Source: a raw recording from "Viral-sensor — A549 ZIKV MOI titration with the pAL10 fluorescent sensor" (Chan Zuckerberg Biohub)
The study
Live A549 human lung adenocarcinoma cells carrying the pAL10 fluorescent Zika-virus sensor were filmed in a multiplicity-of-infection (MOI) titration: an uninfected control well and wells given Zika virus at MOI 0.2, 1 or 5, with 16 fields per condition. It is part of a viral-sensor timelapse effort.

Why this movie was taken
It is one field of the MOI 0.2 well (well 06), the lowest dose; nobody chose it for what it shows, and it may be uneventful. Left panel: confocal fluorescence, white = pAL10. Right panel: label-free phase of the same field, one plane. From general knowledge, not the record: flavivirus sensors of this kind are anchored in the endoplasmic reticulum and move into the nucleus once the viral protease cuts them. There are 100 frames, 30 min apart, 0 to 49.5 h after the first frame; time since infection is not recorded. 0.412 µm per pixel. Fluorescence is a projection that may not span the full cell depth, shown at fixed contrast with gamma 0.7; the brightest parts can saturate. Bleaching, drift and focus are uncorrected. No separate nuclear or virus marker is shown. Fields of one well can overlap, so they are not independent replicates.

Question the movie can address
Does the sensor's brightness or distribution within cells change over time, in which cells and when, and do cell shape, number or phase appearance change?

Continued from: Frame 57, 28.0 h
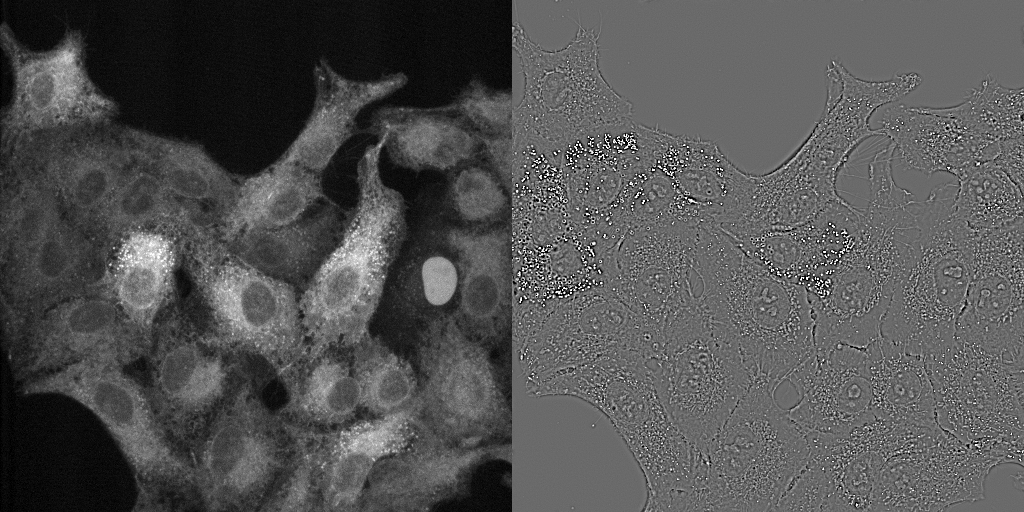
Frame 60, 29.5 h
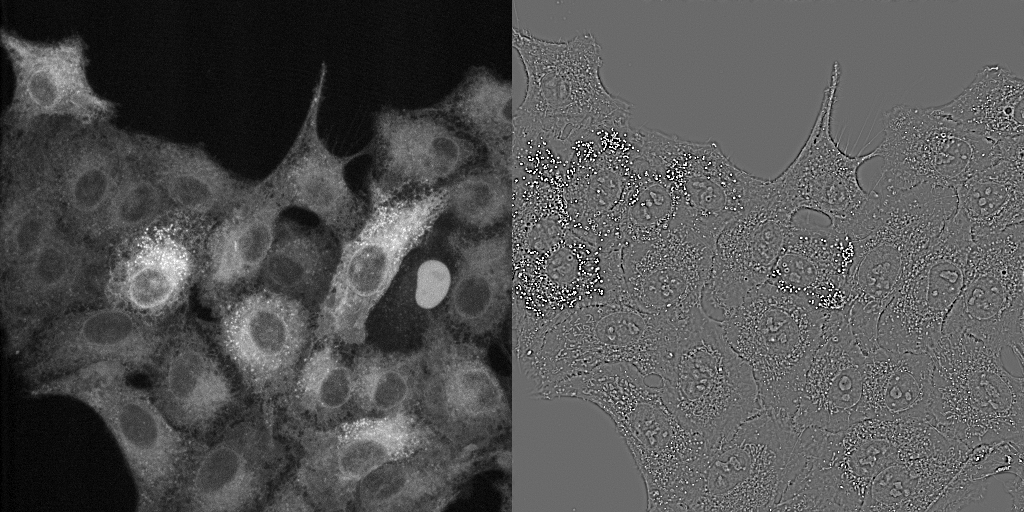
The punctate A549 cell pushes forward into the gap left by the recent division. Its narrow arm leans toward the two daughters at 28.5 h, then ER and puncta stream into a broad new front angled toward the lower one, and by 29.5 h the gap between the daughters is filled. The second punctate cell does the reverse, losing its elongated shape and becoming compact with puncta around most of its nucleus. Its nuclear rim is intact, so it has either lost polarity or begun rounding ahead of mitosis.

The forked edge cell loses one prong between 28.5 and 29.0 h and draws its body back, leaving a long spike, a side tether and retraction fibres to its neighbour. A hole opens beneath it and widens, probably as contacts peel apart.

The converter remains the only sensor-filled nucleus. That nucleus stays lengthened and shallowly indented on the side facing the punctate cell in every frame of this interval, so the shape is not a one-frame effect. A replication compartment could press on it, since Zika builds these beside the nucleus in other cells (PMC13517270), but squeezing by the advancing neighbour would also fit.

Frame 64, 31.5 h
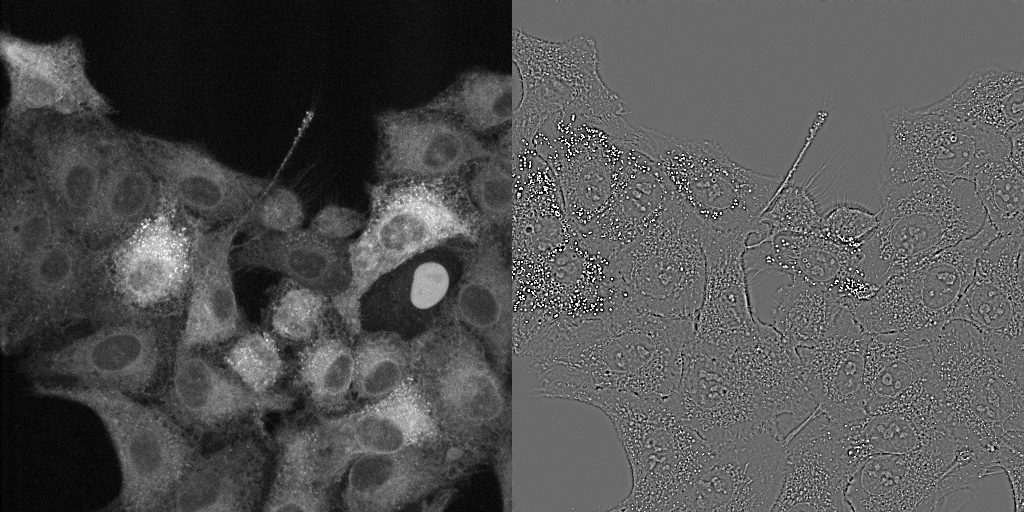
Two neighbouring A549 cells divide almost together, the free-edge cell below the long spike and the compact punctate cell. Both keep nuclear outlines at 30.5 h. By 31.0 h the edge cell's ER surrounds a narrow dark bar, probably a metaphase plate seen edge-on, and the punctate cell's surrounds an irregular dark centre ringed by coarse bright bodies, so its earlier compaction was probably premitotic rounding. Each is a pair of rounded daughters by 31.5 h. Puncta reach both daughters, and their even sensor probably reflects crowded ER over nuclei still rebuilding, not protease release.

The rounding opens gaps around the dim granule-bearing cell. The beaded spike now seems continuous with the rod-bearing neighbour, so it may not have belonged to the dividing cell.

The converter remains the only cell with a bright, sensor-filled nucleus. Its shallow indentation, still present at 30.0 h, smooths toward an oval by 31.5 h, favouring transient squeezing over lasting indentation by viral replication sites.

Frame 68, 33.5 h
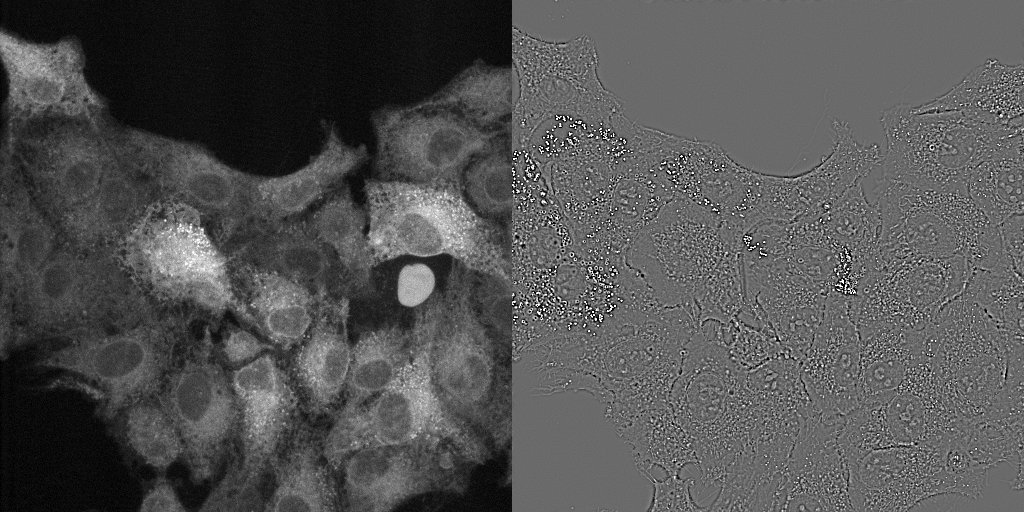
The wave of division continues: the rod-bearing cell and a broad cell at the island's lower edge both enter mitosis. The rod-bearing cell draws back its long body, its spike shrinking by 32.0 h and vanishing by 32.5 h, which supports the spike belonging to it. It rounds around an irregular dark centre at 32.5 h and is two compact bodies at 33.0 h, with a bubbled surface in phase, probably cortical blebbing during cytokinesis. Only one body is clear at 33.5 h; the other may be overlapped by the advancing strongly labelled cell, so early death is not excluded. The broad cell contracts by 33.0 h and is two rounded daughters at 33.5 h.

The earlier punctate daughters show sensor-lined, darker nuclei by 32.5 to 33.0 h, confirming that their even signal was not protease release. One edge daughter sends a process over open substrate, then flattens along the margin.

The converter remains the only sensor-filled nucleus, although neighbours now crowd its dim cytoplasm.

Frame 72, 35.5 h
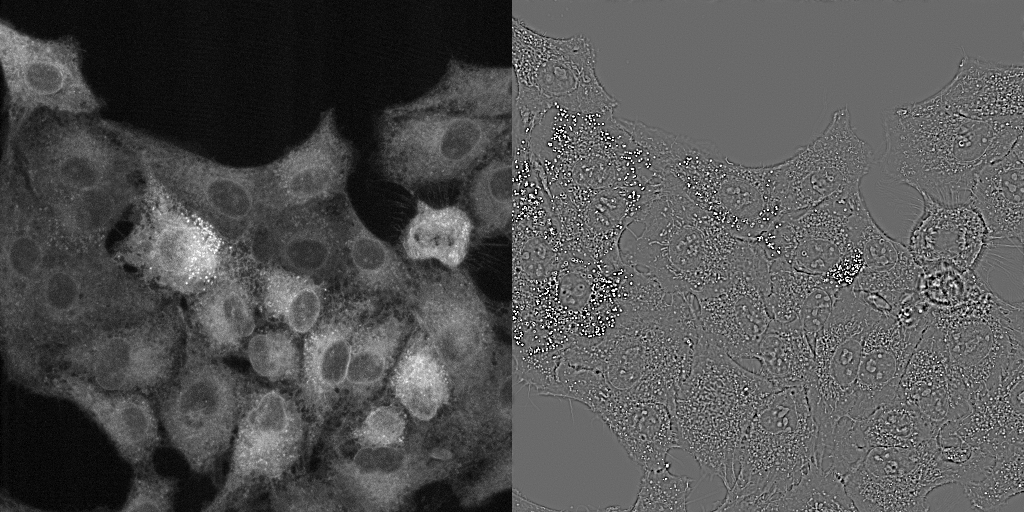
The suspected converter probably dies, about 20 h after its nucleus first paled. At 33.5 h it is still spread, with an intense, smooth sensor-filled nucleus. By 34.0 h it has collapsed into a blebbed cluster holding one small sensor-bright sphere, and by 34.5 h that signal has nearly gone while refractile remains persist in phase. Blebbing fits apoptosis, and the signal loss could mean freed, soluble reporter leaking through a ruptured membrane, or remains lifting out of focus. With a similar Zika reporter, more than half of converted A549 cells died within 16 h (PMC5850402), so virus-induced death is plausible, but one cell without a virus marker cannot prove it. Neighbours spread ER-filled cytoplasm into its place by about 35.0 h. A compact bright body beside the dim granule-bearing cell at 35.0 h might be one of its fragments.

Those neighbours still divide. A punctate cell loses its nuclear outline at 34.0 h, contracts around a dark centre at 34.5 h and is two daughters by 35.0 h. The rod-bearing cell's division did succeed, since two nuclei are visible there by 35.0 h. The strongly labelled cell that bordered the converter has rounded by 35.5 h around paired dark chromosome bars, probably in anaphase, with retraction fibres. No second interphase nucleus clearly outshines its cytoplasm, so spread remains undetected.

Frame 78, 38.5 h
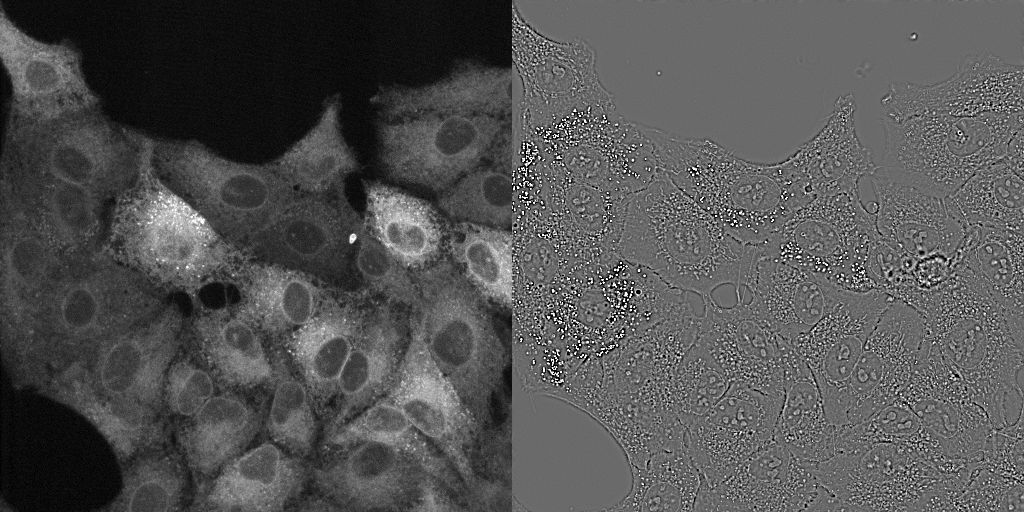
The A549 cells keep dividing after the converter's collapse, and no second interphase nucleus outshines its cytoplasm, so spread of protease activity is still undetected. The strongly labelled cell completes its division as two rounded daughters at 36.0 h. Their pale nuclei regain sensor-lined rims from 36.5 h and darken relative to cytoplasm, again fitting envelope rebuilding. A broad lower cell rounds around a dark chromosome bar at 36.0 h, opening wide gaps; two sensor-lined nuclei occupy its place by 37.0 h, and the gaps largely close by 38.0 h as cells respread.

The converter's refractile remains persist in phase without matching sensor signal. Beside the dim granule-bearing cell, where a compact bright body lay at 35.0 h, a faint elongated one is seen at 36.0 h and compacts and brightens through 38.5 h, drifting toward the free edge. The dip and return suggest a fragment moving through focus rather than new sensor. It could be apoptotic, perhaps engulfed, or other debris; it is too small to be an interphase nucleus. Below the punctate cell, contacts separate again by 38.5 h.

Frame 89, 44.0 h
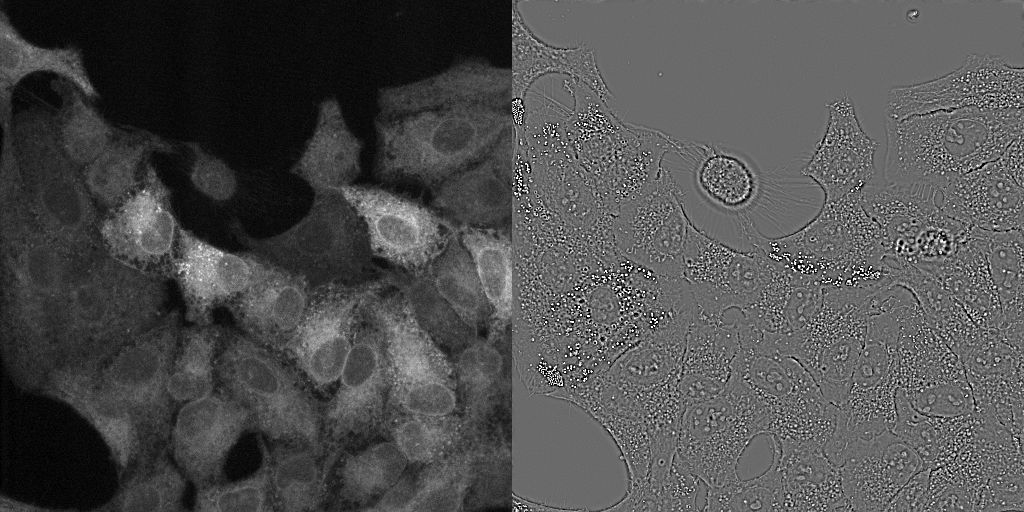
The A549 cells keep dividing, and no interphase nucleus clearly outshines its cytoplasm, so a second sensor converter remains undetected about 10 h after the first collapsed. The punctate cell is still spread at 40.5 h but by 41.0 h has contracted into a furrowed, sensor-packed body on radiating retraction fibres. By 41.5 h it is two separate daughters, both carrying puncta, and their spreading helps narrow the gap below by 44.0 h.

Cells next to the converter's remains also still cycle. A broad cell there, flat with a dark nucleus at 41.0 h, holds a dark chromosome bar at 41.5 h, and two daughters with sensor-lined nuclei occupy its place by 43.0 h. At the lower edge another cell rounds around a dark centre at 39.5 h.

A dim, granule-rich cell on the opposite side of the island rounds by 43.0 h; by 43.5 to 44.0 h two small, pale nuclei occupy its place, probably daughters whose paleness fits recent envelope rebuilding. The granule-bearing edge cell shows an irregular dark chromosome mass at 43.5 h and is round by 44.0 h, its fibres still anchored to its former footprint, so it is in mitosis.

The bright body near the converter's remains is gone by 39.0 h, through degradation or movement out of focus; the refractile remains persist.

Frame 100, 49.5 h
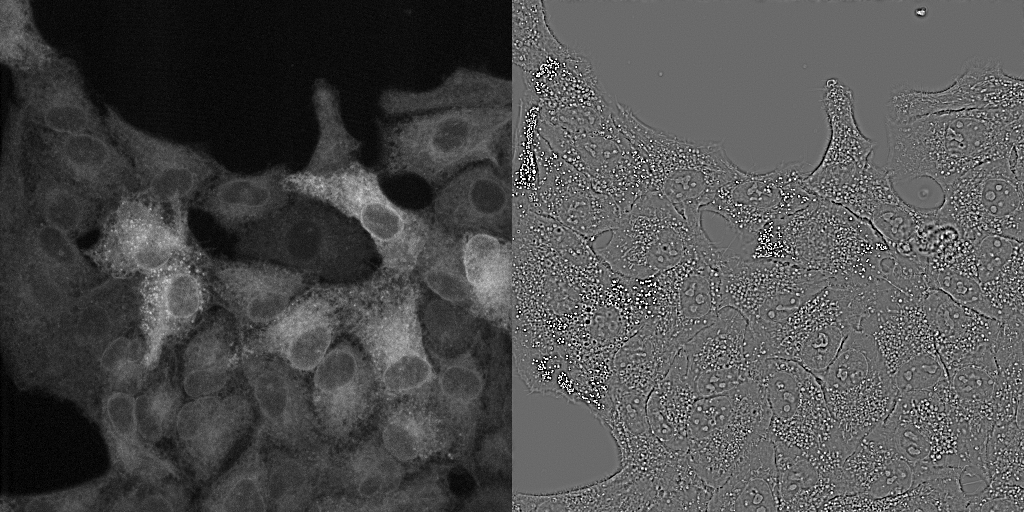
The A549 cells end the movie still dividing, with one suspected converter and no second interphase nucleus clearly outshining its cytoplasm. The rounded granule-bearing edge cell completes mitosis: by 44.5 h two daughters occupy its place, and their sensor-lined nuclei are visible by 46.0 h as they reseal most of the margin. Two more cells round up on the side of the island away from the converter's remains. One contracts around a dark centre at 46.0 h, though its daughters are hard to trace. The other, nearer the lower margin, rounds at 47.0 h, is two compact bodies by 47.5 h and has sensor-lined daughter nuclei by 49.5 h. Each opens a gap that is largely filled about an hour later, consistent with respreading.

The strongly labelled cell extends a pointed process along the dim granule-rich cell by 48.5 h, while a punctate cell elongates downward, so motility also persists.

The converter's refractile remains persist. Its conversion and collapse fit infection followed by death, but detectable protease activity never spread here. Latent, weak or sensor-silent infection in the others cannot be excluded.

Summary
The A549 cells carry pAL10 on ER and nuclear-envelope membrane, so uncut sensor leaves nuclei dark with bright rims, as at 0 h. Cleavage by Zika NS2B-NS3 should free the fluorescent part to enter the nucleus. One cell behaved this way. Its nucleus matched its neighbours at 11.0 h, was evenly filled by 13.0 h, and overtook its own perinuclear cytoplasm at about 15.5 h. Nuclear sensor then nearly doubled from 16.0 h to about 25 h and changed little afterwards, while the cytoplasm lost roughly two thirds by 25.0 h and about 70% by 29.5 h, as expected if the ER pool was cut and not replaced. The cell stayed spread until 33.5 h, then collapsed into blebs at 34.0 h, leaving remains that persisted in phase.

The other cells kept dividing, from the first division at 0.5 to 1.5 h to one that split at 47.5 h. Each rounding pulled gaps open, and respreading and lamellipodia largely resealed them. A dozen visible nuclei became roughly thirty, through division and some migration, and neighbours covered the dead cell's place by about 35.0 h.

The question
The movie answers partly. Sensor distribution clearly changed in one cell (dark-nucleus neighbours at 16.0, 25.0 and 31.5 h; collapse at 34.0 h). No second interphase nucleus clearly outshone its cytoplasm through 49.5 h. Brightness also rose in rounded mitotic cells, probably from crowded ER, and paler nuclei shared by many cells probably reflect focus. Cell number rose, and shapes changed mainly through division and crawling; lasting refractile remains appeared only with the collapse.

Infection followed by death is the likeliest reading of the converter. Frames sampled from two uninfected fields showed no such nucleus, one MOI 1 field showed many, and in published work with a similar reporter most converted A549 cells died, over half within 16 h (PMC5850402). Still, no virus marker confirms it here, one cell in one field cannot give an infection rate, and sensor-silent infection elsewhere remains possible.

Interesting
1. The converter did not divide during about 20 h of nuclear signal, while many neighbours did, including one beside its remains at 41.5 h. Infection might block its cycle, or it may simply have been a slow cell; confidence is low with one cell. Pairing pAL10 with a cell-cycle reporter across all fields and the uninfected well would test this.

2. Strongly labelled cells gather sensor-bright puncta beside sensor-poor nuclei and pass them to daughters (31.5, 41.5 h). Similar puncta occur in uninfected cells, so infection is not needed to make them; excess reporter in endolysosomes is a likely identity. Lysosome and ER markers would test this, and viral NS3 or double-stranded RNA staining would show whether infection adds to them.

3. Cells packed with refractile granules occur from 0 h, and dividing ones give granules to both daughters (7.0, 10.5 h). I am confident of inheritance, but not of content. Lipid-droplet dye and lamellar-body markers would identify them, and single-cell tracking against sensor conversion would show whether such cells differ in susceptibility; none visibly converted here.

